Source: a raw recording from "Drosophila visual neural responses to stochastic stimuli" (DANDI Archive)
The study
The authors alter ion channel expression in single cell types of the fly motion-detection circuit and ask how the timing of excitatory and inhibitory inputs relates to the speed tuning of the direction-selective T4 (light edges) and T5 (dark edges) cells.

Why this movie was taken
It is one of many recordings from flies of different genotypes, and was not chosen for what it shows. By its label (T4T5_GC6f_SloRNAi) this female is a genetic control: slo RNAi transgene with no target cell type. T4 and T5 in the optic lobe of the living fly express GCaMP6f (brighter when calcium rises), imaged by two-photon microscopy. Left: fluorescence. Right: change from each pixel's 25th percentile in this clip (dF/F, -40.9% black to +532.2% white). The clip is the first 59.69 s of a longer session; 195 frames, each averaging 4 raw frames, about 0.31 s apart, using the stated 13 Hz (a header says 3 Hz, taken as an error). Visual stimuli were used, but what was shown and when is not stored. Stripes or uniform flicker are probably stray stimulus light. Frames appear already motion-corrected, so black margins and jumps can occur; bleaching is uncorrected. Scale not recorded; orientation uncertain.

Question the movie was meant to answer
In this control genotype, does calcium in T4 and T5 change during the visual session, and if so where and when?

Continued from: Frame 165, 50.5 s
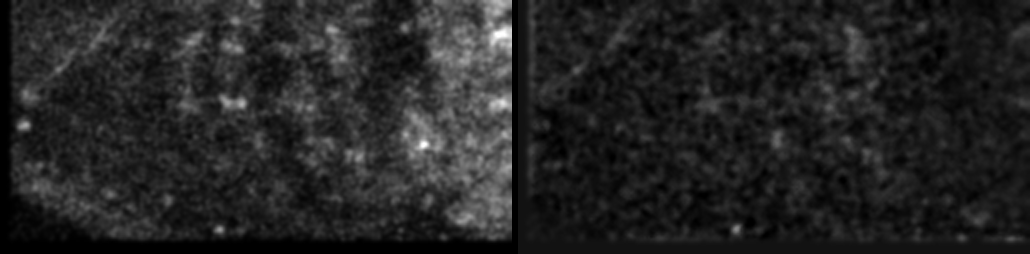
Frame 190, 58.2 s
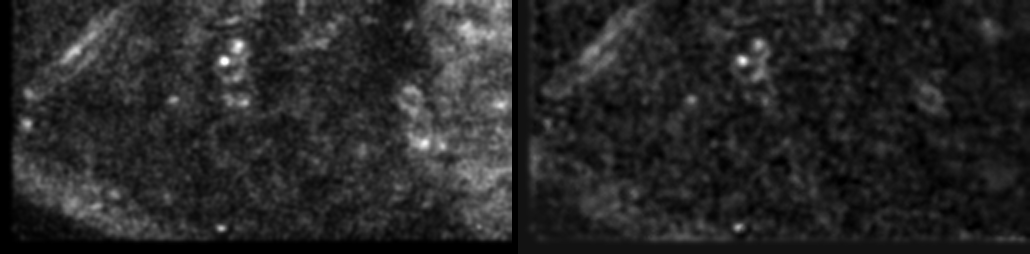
T4 and T5 fade to rest and then respond in a clear succession along the layers. At 51.1 s thin vertical rises still line several of the probable layers; they are gone by 51.7 s. A small patch with a short stalk, between the central columns and the dense cluster, brightens at 52.3–52.9 s and fades by 54.2 s, leaving the field quiet.

A new response starts at 55.7 s. A rounded patch near the earlier one peaks about 200% above baseline at 56.3 s. A bent neurite beside it peaks at 57.2 s, about 170%, as the patch fades; these are separate structures lit in turn, not one unfolding. A varicosity beside the central row is brightest at 56.9–57.5 s, about 300%, and the two varicosities above the row rise from 56.9 s to about 270% by 58.2 s. Activity thus moves along the layers in about two seconds, as when an image moves over successive columns of the retinotopic map, though the stimulus is unknown.

By 58.2 s the oblique fibre is active as paired strands, and a ring at the border of the dense cluster has risen by about 80%, probably a cell body. Landmarks stay within a few percent of their positions, so movement explains little of this.

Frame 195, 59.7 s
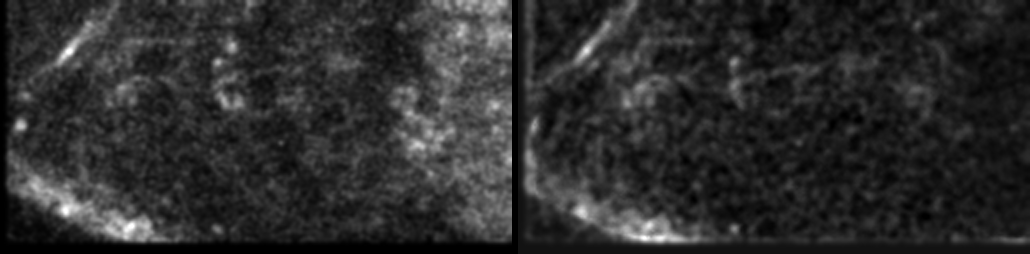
T4 and T5 end the clip in the middle of a response, with activity passing from the varicosities to the oblique fibre and then to the lower corner layer. The fibre's strands merge into one bright segment at 58.5 s, about 180% above baseline, dip to 120% and recover by 59.7 s. The varicosities above the central row fall from about 250% at 58.5 s to 70–90% by 59.1–59.4 s, a decline over a second that suits GCaMP6f decay. The ring beside the dense cluster, probably a cell body, peaks near 95% at 58.5 s and falls more slowly.

The lower corner layer doubles its rise from 59.1 to 59.4 s and reaches about 200% at 59.7 s, with bright spots in its interior, as an arched process near the fibre and a thin strand toward the dense cluster appear. A similar order ran from 9.8 to 12 s, where the layer's rise went with strong activity across the layers. The edge varicosity shifts outward slightly, but too little to light the layer's interior.

The clip stops before this rise decays. Over the minute, calcium rises came in bouts separated by rest, which favours responses driven from outside over steady spontaneous firing.

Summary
T4 and T5 detect moving light and dark edges. Preferred motion depolarises them, calcium enters and GCaMP6f brightens. From other work, their axons fill four lobula plate layers, one per preferred direction, and their cell bodies lie in the lobula plate cortex (PMC6797552). With no cell type targeted, slo RNAi should leave the circuit normal.

Here T4 and T5 alternated between rest and bouts of local calcium entry. Rest covered about 0–8, 16–19.4, 29.5–31.4, 40.3–44.9 and 54.2–55.4 s. Bouts began near 8, 20, 32, 45 and 56 s, roughly every 12 s. The strongest, at 12–13.5 and 33.5–34.5 s, lit the lower corner layer, oblique fibre, branching neurite and a strand crossing the layers; at 36.6–39 s two varicosities and a patch reached 300–400% above baseline. The dense zone, probably cell bodies, rose by about 28% on average near 13.5 s, and single bodies by 70–100%. The large sideways jumps were matched by changes in the margins, so the tissue itself moved little.

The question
Yes: calcium changes, in bouts, chiefly in the four bands that are probably lobula plate layers, in the lower corner layer and its connecting neurites, and in a few cell bodies. These rises remain after the field is aligned, decay over about a second in neurites and more slowly in somata, and resemble those in a control fly with a steadier field. Across three other control flies, active periods coincide with these more than random time shifts would allow (p about 0.002), although one fly alone does not. A common visual stimulus is the likely cause, but its content and timing are not stored, so direction tuning and slo's role cannot be judged. Small focus changes, most likely near 22–24 and 32–36 s, may distort some amplitudes. Responses stayed local; no whole layer lit at once.

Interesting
1. Bouts recur about every 12 s, and activity sometimes advances along the layers, at 8–10 and 56–58 s. An edge or pattern moving over the retinotopic map could do this. I am fairly confident of the rhythm, less of the cause. Recovering the stimulus record and aligning it to these onsets would test it.

2. In the two strongest bouts the lower corner layer peaks first, the crossing strand and terminals about half a second later, and a cell body stays bright longest. This could be signals passing from dendrites to axons, or different cells recruited in turn. I am fairly sure of the order, unsure of the meaning. Sparse labelling with faster volumetric imaging would decide.

3. One thin strand joins swellings in different bands at 13.2 and 34.2 s and is active again at 20–24 s. It may be an axon or cell-body fibre crossing the layers. I am moderately sure it is one neurite. Tracing a single labelled cell with a presynaptic marker would identify its output sites, and a calcium-insensitive red marker would exclude movement.

